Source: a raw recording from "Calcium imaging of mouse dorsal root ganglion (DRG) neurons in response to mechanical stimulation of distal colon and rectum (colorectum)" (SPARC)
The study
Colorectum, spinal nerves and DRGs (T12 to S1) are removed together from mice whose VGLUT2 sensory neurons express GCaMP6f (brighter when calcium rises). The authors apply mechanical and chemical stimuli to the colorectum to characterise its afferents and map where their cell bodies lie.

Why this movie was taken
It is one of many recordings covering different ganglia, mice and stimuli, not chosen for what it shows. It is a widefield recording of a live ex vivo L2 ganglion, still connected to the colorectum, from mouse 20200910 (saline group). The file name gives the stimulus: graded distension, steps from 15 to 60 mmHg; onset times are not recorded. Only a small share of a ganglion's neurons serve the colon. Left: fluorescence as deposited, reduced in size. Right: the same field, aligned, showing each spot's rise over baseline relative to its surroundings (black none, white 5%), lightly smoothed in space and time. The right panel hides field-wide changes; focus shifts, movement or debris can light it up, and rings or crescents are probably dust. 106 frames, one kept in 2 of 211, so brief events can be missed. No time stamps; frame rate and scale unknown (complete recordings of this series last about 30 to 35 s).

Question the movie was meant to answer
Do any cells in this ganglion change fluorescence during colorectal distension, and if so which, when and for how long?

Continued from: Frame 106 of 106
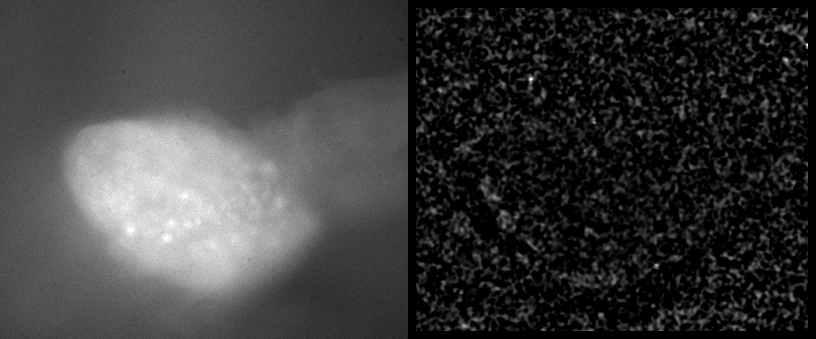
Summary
Stretch of the colon wall opens mechanosensitive channels in afferent endings. If the resulting spikes invade an L2 soma, calcium enters through voltage-gated channels and GCaMP6f brightens, then recovers over one to two seconds (PMC6513768). Over about 30 to 35 s (estimated, roughly 0.3 s per frame), this ganglion moved in a regular sequence and showed no confirmed firing. It was displaced four times, from about frames 6 to 18, 24 to 37, 43 to 56 and 61 to 75. Onsets were 18 to 19 frames apart (a little under 6 s) and each hold lasted 13 to 15 frames (about 4 to 5 s). The shifts were about a half, three quarters, up to nine tenths and one and a quarter soma widths. A recording of the same ganglion in another layer under the same stimulus has onsets and releases at the same frame numbers. The capsule rise changed with position and never resolved into cells. Two somata rose weakly in the displacements, most clearly in the last, and fell with each release. From frame 77 the ganglion was nearly still and no neuron visibly fired.

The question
No cell shows a confirmed calcium response. The brightest soma rose by about 0.8 to 1.1% in the first three displacements and nearly 2% in the fourth; a modestly bright cell nearer the trunk did so more weakly at first and to a similar level in the fourth. Both lasted as long as the ganglion stayed displaced and fell without the delay calcium clearance should add. Other somata dimmed at the same times, and in the other layer the cells at these two positions dimmed slightly instead of brightening. Refocusing therefore fits better than firing. Nothing else soma-sized rose and decayed independently of movement: brief test transients of 3% added to the movie were mostly recovered, those of 2% only about a third of the time, and those of 1% not at all. A weak response, or one that followed each step exactly, could be hidden. A quiet L2 would be unsurprising, since mouse distal-colon neurons lie mostly in L6, with far fewer in S1 and T13 to L1 (PMC11263295).

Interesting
1. The movement may itself report the stimulus. Four evenly timed holds, the last the largest, match the group's published protocol of 15, 30, 45 and 60 mmHg for five seconds each (PMC6513768), and their repetition at the same frames makes chance knocks unlikely. I am fairly confident that they mark the pressure steps, less sure whether the colon pulls through the nerve or the pressure line moves the chamber. A logged pressure trace, and distension with the nerve slackened or clamped, would test this.

2. In the third hold the ganglion crept back by about a third before release, while in the other layer's recording it did not. The colon wall relaxing under pressure, a contraction or a slipping nerve could explain this. Confidence is low. Colon video with and without nifedipine to block smooth muscle would separate them.

3. The two rising somata show how distension can imitate an afferent response, because the artefact has the right timing and grows at the largest step. A calcium-insensitive reference fluorophore, focal stacks during each step and colonic retrograde tracing would separate focus from calcium.

4. The brightest somata keep a steady glow at rest. High GCaMP expression, raised resting calcium or injury could explain this. A viability dye and a final high-potassium challenge would show whether they can still respond.

